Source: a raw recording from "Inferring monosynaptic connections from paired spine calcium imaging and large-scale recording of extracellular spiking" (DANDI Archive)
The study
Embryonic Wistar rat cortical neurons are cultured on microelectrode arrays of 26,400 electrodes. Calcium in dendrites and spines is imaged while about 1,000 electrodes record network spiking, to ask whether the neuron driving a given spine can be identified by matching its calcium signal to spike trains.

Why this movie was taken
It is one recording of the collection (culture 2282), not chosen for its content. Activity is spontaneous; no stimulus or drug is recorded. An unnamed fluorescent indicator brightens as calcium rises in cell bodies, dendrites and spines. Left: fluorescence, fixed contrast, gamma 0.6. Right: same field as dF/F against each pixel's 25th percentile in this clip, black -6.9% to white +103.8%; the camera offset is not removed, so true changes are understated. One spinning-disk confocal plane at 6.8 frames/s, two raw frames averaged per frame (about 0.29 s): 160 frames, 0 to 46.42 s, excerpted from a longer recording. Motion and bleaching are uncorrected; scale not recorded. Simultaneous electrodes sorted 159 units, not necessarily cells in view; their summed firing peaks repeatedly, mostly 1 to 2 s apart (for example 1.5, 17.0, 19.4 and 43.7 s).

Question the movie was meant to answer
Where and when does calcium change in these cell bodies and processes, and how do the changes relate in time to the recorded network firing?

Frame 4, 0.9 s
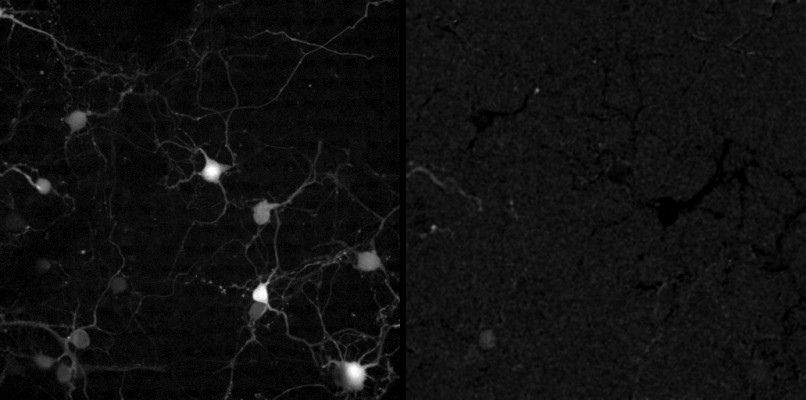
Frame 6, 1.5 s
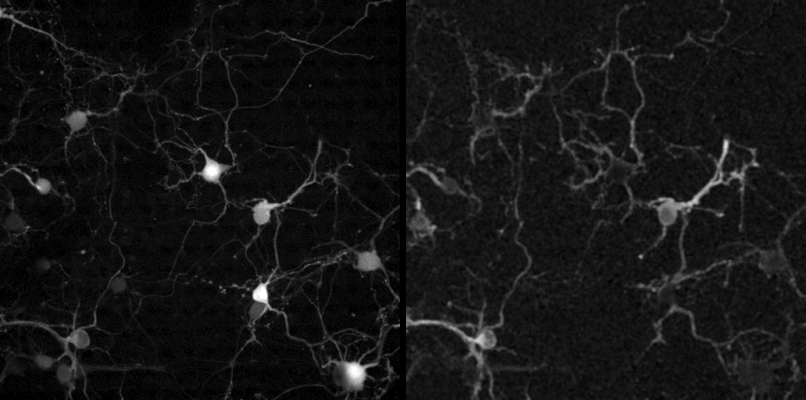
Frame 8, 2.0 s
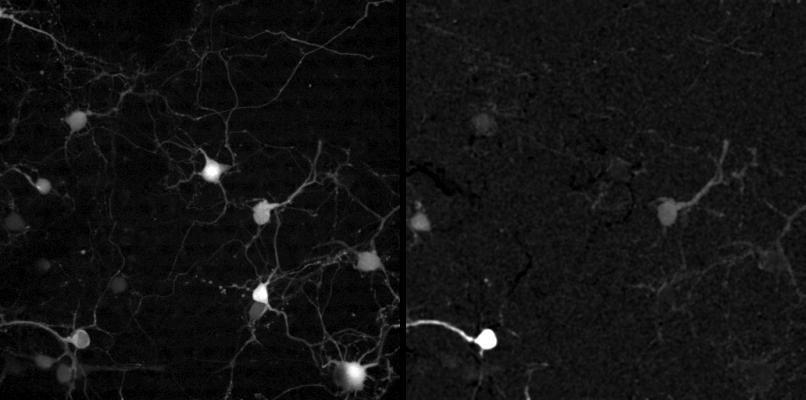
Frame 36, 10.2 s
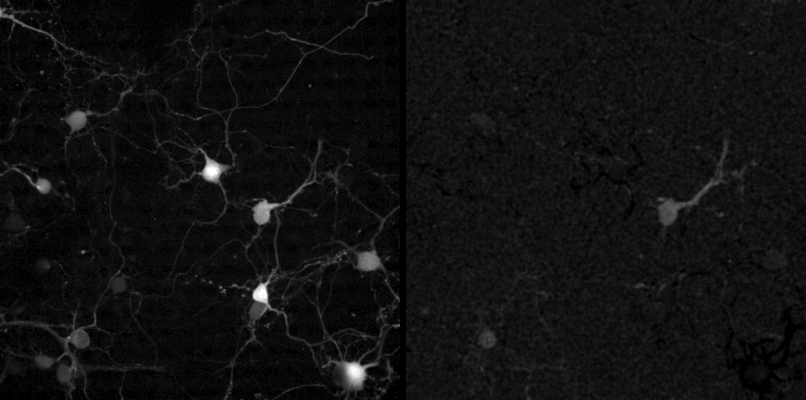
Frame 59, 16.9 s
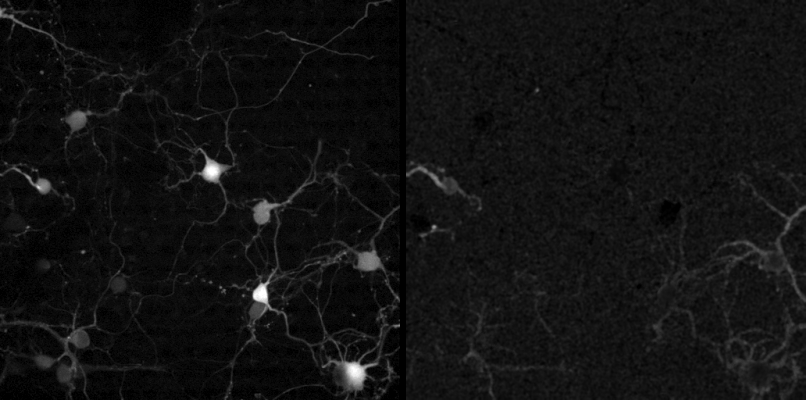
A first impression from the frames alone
Two separated hotspots light in the same inter-burst frames, together with the left-edge neurite. The notes describe the spot at the dendritic fork as a single site. The close-ups show a second tiny spot well below it, lit at 0.9, 43.5 and 46.4 s, when the fork spot is also lit and the left-edge neurite is raised, while most of the surrounding tree is weak or dark. Distant spots that share timing could be contacts of one axon, perhaps from the left-edge neuron, which is active between bursts. They could also be two sensitive sites on one tree. If a single presynaptic cell drives both, this is the kind of spine-to-driver pairing the study seeks, seen here outside bursts where synchrony does not hide the match. The shared driver is a guess.

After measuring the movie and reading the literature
Distant calcium spots may share one axon
In one recording of cultured rat neurons, a bright calcium spot at a dendrite's fork rose in 33 of 38 flashes of a distant row of tiny beads, and in only 2 of 8 rises of the dendrite beside it that the beads did not share, so spot and beads may belong to one axon.

What cannot be shown comes first. No axon is seen joining the spots, no marker names either as pre- or postsynaptic, and the fork spot decays more slowly than the beads, as a postsynaptic site might. The dataset's spike trains and raw frame rate were not available.

What is seen is one pair in one movie. A spot at a dendrite's fork and a second about 115 px away correlate at 0.90, and at 0.91 with bursts masked; the shift-null maximum is 0.23. The second spot is the brightest of a row of beads. A seed made from beads alone finds the fork spot as its best match elsewhere (0.90; next separate site 0.68). The fork spot rises in 33 of 38 bead onsets, but 3 of its 30 large rises have no bead rise.

The left-edge neurite is raised in the quoted frames, yet outside bursts it correlates at only 0.34-0.36, and it disagrees with the fork spot in many frames. It remains the best-correlated cell in view.

Whether the fork spot belongs to the dendrite beneath it is the key question. In a joint fit it follows the beads, with a shaft coefficient not distinguishable from zero. It joins 2 of 8 shaft rises that the beads do not share. Of 12 spots on this neuron's upper dendrites, 10 follow the shaft closely; the fork spot and one other do not. I infer that it is more likely a varicosity of the beaded axon lying on the dendrite (about 62%) than a postsynaptic site driven by that axon (about 28%). The slower decay, the slight lag and the fork-only rises are why the second stays open.

Could the data handling have made this? Drift, saturation and ghosts do not explain it, and further averaging does not make unrelated pairs match. A single confocal plane cannot tell a bead on a dendrite from part of the dendrite. Averaging two raw frames into 0.29 s hides any synaptic delay. The 46 s excerpt limits the shaft-only events to 8.

Correlated boutons scattered along one axon are known, found by the same seed-map method (PMC5974322). In rec_15975300 a single bead picks out 19 sites at 0.6 or more, against a shifted maximum of 0.45, so the general pattern is not unique. The spot on a dendrite is one case, not looked for elsewhere. By inference, testing a spot against its own shaft would help to keep axonal beads from being taken for spines.

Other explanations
1. The fork spot is a postsynaptic site driven by the beaded axon, about 28%. For: it lies on the dendrite, decays more slowly, trails slightly, rises without the beads in 3 of 30. Against: it shared only 2 of 8 shaft-only rises, where a dendritic site should share most; spread along the shaft falls to about zero once cell-wide activity is included (coefficients 2.79 at the spot, then 0.36, 0.14, -0.01). A first regression without that control did show a gradient, and the neighbouring shaft rose 0.13-0.19 in 9 isolated bead onsets while the soma did not.
2. Two sites on the upper-left neuron's own tree, under 4%. Against: soma partial r 0.02; shaft results above.
3. Axon of the left-edge neuron, about 5%. For: best-correlated cell (0.47; onsets 0.57). Against: disagreement in 17 and 9 frames.
4. Optical ghost, motion or shared network drive, under 2%.

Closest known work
Nearest opened: PMC5974322: spinning-disk calcium imaging of thalamocortical boutons in mouse cortex. Same: scattered boutons with highly correlated traces (over about 0.6), found by seed-pixel maps and attributed to one neuron's arbor. Differs: in vivo, sparsely labelled axons, no labelled dendrites beneath. What is left as new is one case: a bead-matched spot lying on a labelled dendrite and mostly not following it.
PMC13254171 (opened, passages): synaptic calcium ROIs in culture under TTX and zero magnesium, read as postsynaptic; no shared-axon matching in the passages read.
PMC3269225 (abstract only): photoactivated presynaptic cells with spine calcium imaging.
PMC12488484 (abstract only): corticostriatal bouton activity, diverse on one branch.

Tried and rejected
Left-edge neuron as driver. The upper-left neuron's own tree or axon. A gradient down the shaft as a sign of a postsynaptic response (gone). Optical ghost. Any visible soma as source. Extra frame averaging as cause. 'The fork spot ignores its dendrite', kept only in weakened form: 2 of 8 shaft-only rises are shared. Earlier shaft-only events (10) were chosen on a shaft site farther away; the 8 in a check use the adjacent shaft. Not possible: raw frame rate, unit spike trains, tracing a connecting axon.

